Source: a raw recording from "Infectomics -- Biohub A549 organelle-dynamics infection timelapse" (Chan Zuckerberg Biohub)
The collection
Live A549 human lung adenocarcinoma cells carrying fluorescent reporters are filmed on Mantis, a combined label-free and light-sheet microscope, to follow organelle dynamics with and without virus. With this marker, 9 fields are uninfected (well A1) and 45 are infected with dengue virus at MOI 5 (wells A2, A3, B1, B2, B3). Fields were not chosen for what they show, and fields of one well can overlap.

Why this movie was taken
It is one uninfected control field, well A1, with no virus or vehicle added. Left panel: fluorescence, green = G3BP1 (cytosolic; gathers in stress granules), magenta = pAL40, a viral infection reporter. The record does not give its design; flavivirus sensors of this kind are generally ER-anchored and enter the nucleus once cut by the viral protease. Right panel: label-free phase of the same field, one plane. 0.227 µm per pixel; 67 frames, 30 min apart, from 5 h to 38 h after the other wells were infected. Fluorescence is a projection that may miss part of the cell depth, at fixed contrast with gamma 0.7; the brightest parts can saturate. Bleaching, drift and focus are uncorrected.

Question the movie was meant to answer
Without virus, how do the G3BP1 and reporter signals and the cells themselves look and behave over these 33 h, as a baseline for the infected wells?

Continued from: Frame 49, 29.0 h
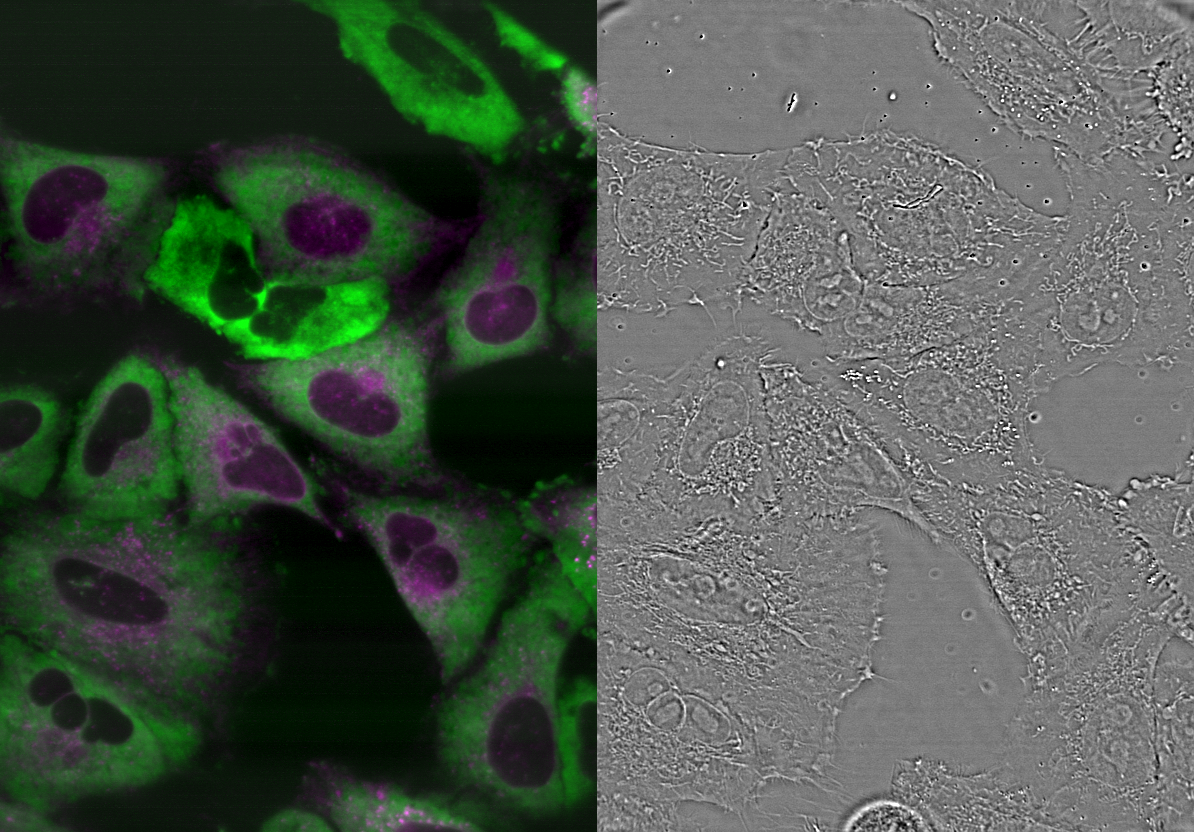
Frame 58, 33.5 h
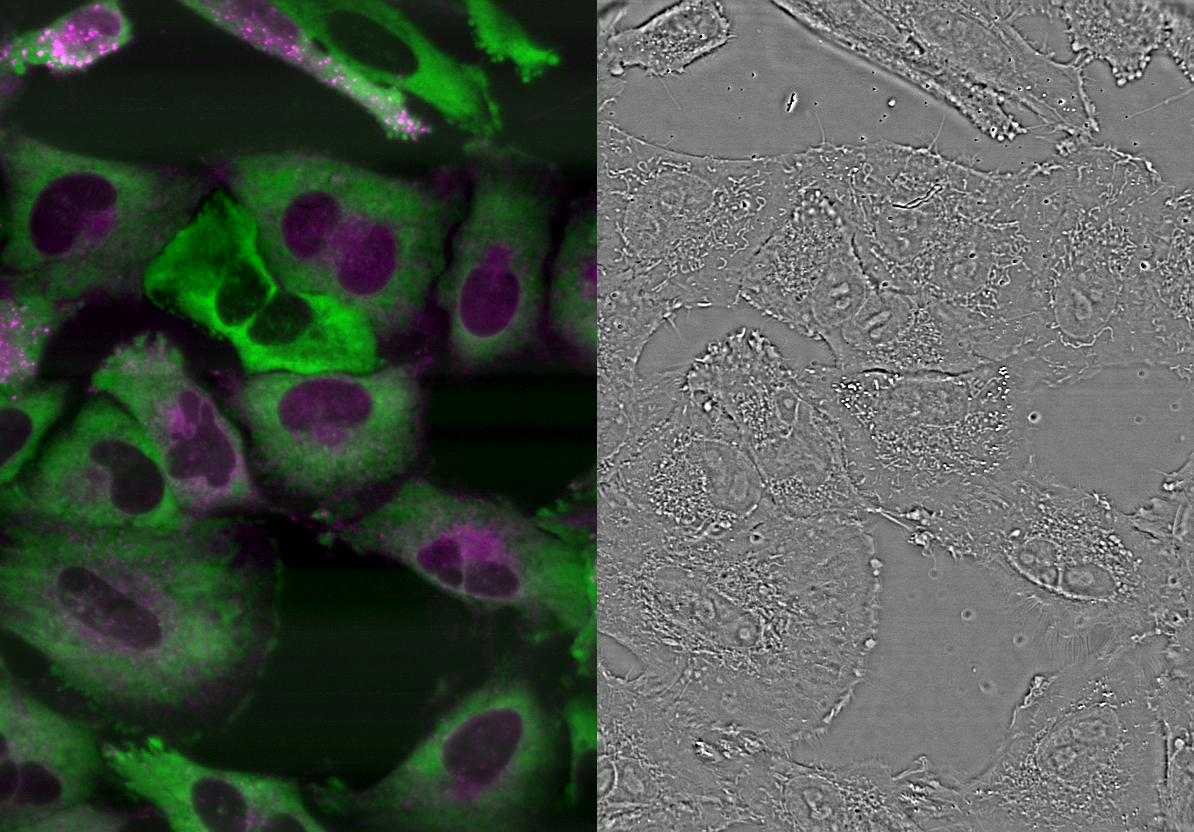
The cell above the strong expresser's daughters has divided but probably failed cytokinesis, becoming binucleate. By 31.0 h it rounds and G3BP1 floods its nuclear space, while pAL40 forms a radial pattern at its centre, perhaps reporter on or around condensed chromosomes. At 31.5 h two blebbed, ruffled daughters lie side by side, and at 32.0 h a cleft still separates them, each with a re-formed nucleus. The cleft shrinks to a small pore at 32.5 h and is gone by 33.0 h, when both nuclei lie in apparently continuous G3BP1-filled cytoplasm around a shared pAL40 cluster, as expected if the furrow regresses before abscission; closely overlapping daughters remain possible. This could explain some multinucleate cells here. Both nuclei retain diffuse pAL40 without virus.

The lower-edge sphere gives way to a blebbed, respreading cell, supporting mitosis, though its sister is uncertain.

A pAL40-rich cell migrates in along the upper edge and elongates. Its puncta are about as bright as the field's were at 5 h and several times brighter than the present residents', so the residents' puncta have faded or the newcomer expresses more. Below the strong expressers, a nucleus and its pAL40 cluster again turn together. G3BP1 forms no clear granules.

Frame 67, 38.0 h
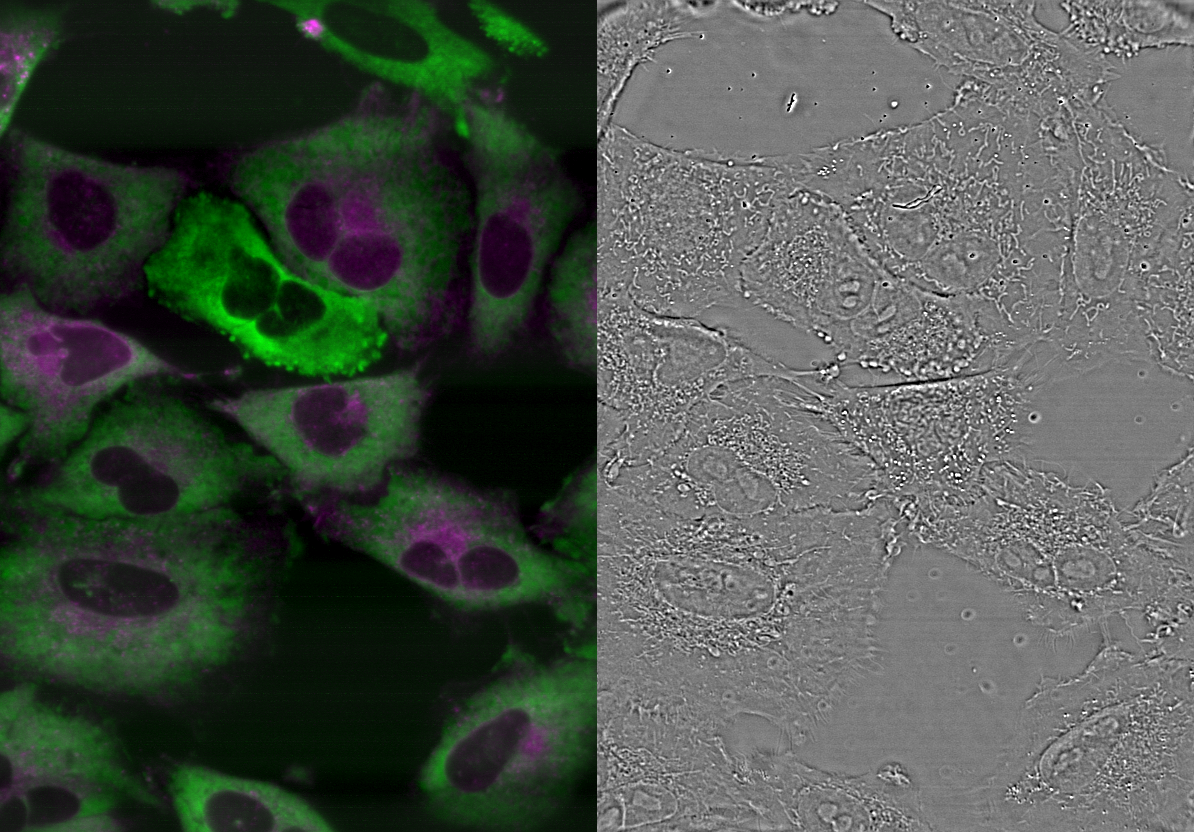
The multilobed, pAL40-bearing cell below the strong expresser's daughters breaks out from between its neighbours. By 35.0 h it is a compact, heavily blebbed wedge in the side gap, and by 36.0 h it has respread there. A thin pAL40-bearing strand at 36.5–37.0 h is probably its trailing tail. Its nuclear lobes separate around the pAL40 cluster during compaction, then mostly merge in projection by 38.0 h, so this was contraction and migration, not mitosis. Its nucleus is conspicuous for diffuse pAL40, yet no brighter than the cytoplasm around it, so it is not activated.

The binucleate cell keeps both nuclei around one pAL40 cluster for 4.5 h more, strengthening failed cytokinesis. Right of the central gap, a ruffled lobe appears at 36.0 h and is largely withdrawn by 36.5 h. The pAL40-rich cell at the upper edge thins to a strand and draws away by 37.5 h.

Round G3BP1 knobs line the strong expresser daughters' lower margin at 38.0 h, matching blebs in phase. No cell visibly divides or dies here. The baseline thus ends without clear stress granules, despite migration and repeated mitoses, and pAL40 visible over a nucleus is not by itself a sign of infection unless it exceeds the cytoplasm.

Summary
These uninfected A549 cells stayed alive, motile and dividing, with G3BP1 dispersed in the cytosol, as expected while translation is unblocked. G3BP1 brightened in blebs and ruffles, probably because cytoplasm is thicker there, and smoothed as cells flattened. Cells advanced and withdrew over hours; the largest repeatedly reversed beside the central gap.

Five divisions were followed: one left of the cluster (8.5–9.5 h), one right of the gap (13.5–14.5 h), two nearly together (24.5–25.5 h), and one at 31–33 h that probably failed cytokinesis. Lower-edge roundings at 12 and 29 h were probably divisions too; one at 24.5 h is cut by the edge. G3BP1 flooded the nuclear space when envelopes broke down and was excluded again once they re-formed. Blebbed daughters respread within about half an hour to nearly six hours.

pAL40 began as bright puncta beside nuclei over a diffuse background that included the nuclei; puncta dispersed in mitosis and regathered afterwards. By 38 h the residents' puncta were faint and most remaining signal was diffuse. No death was confirmed. A plate-wide shift of about 15 µm at 24.5–26 h moved all cells together and pushed some lower-edge cells out of view.

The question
The movie answers this well for G3BP1: no obvious stress granules from 5 to 38 h, even through rounding, blebbing and mitosis (9.0, 10.0, 16.0, 25.0 h). Peripheral knobs (5.0, 38.0 h) match blebs in phase, and bright spots in the lower-edge strong expresser are mainly pAL40. A dengue field (well A2), by contrast, shows sharp G3BP1 spots from about 17.5 h.

For pAL40 it gives a usable baseline. Puncta can overlie nuclei after division (16.0, 25.5 h) or without it (20.5 h), and diffuse nuclear signal is present from the start rather than appearing late. It does not rise: the median nuclear-to-cytoplasmic ratio is near 1 at 5 h and about 0.75 at 38 h. Across this and two other control fields 95% of nuclear measurements stay below about 2, whereas in the dengue field the median is about 12 from 17 h, with nuclei several times brighter in absolute terms. A ratio separates them; the eye alone may not, because nuclei exclude G3BP1. Weak early cleavage could still hide in the baseline. The projection cannot separate signal inside nuclei from signal above them, and one field cannot give population rates of division or death.

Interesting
1. pAL40 puncta fade in resident cells but not in newcomers. In the largest cell, which never divides, puncta brightness falls about fivefold, against roughly 45% for cytoplasmic G3BP1, so dilution by division cannot explain it there. Cells entering at 26.5–34 h carry puncta near the 5 h brightness. Bleaching during repeated imaging fits best, but newcomers may simply express more, and turnover remains possible (fade sure, cause moderately). Test with reduced light exposure, lysosome and Golgi markers, and a protease-resistant reporter.

2. Cytokinesis probably failed at 32–33 h: the cleft shrank to a pore, then two nuclei shared one pAL40 cluster through 38 h (moderately sure). The strong expresser's daughters also lie with adjoining nuclei, but no dark cleft was resolved between them even at 25.5 h, and their organelle masses stay apart, so there is no evidence of late fusion. Failed cytokinesis could generate multinucleate cells. Test with membrane and DNA labels, and with unlabelled, unilluminated A549 cells to exclude reporter or light effects.

3. Nuclei turn together with the pAL40 cluster, and one turned a quarter turn (18–19 h) then back (22–23.5 h); lobes often ring the cluster. Centrosome-linked motors probably turn and indent the nucleus (turning fairly sure, mechanism a guess). Test with centrosome, Golgi and lamin markers, plus dynein inhibition or microtubule depolymerisation.

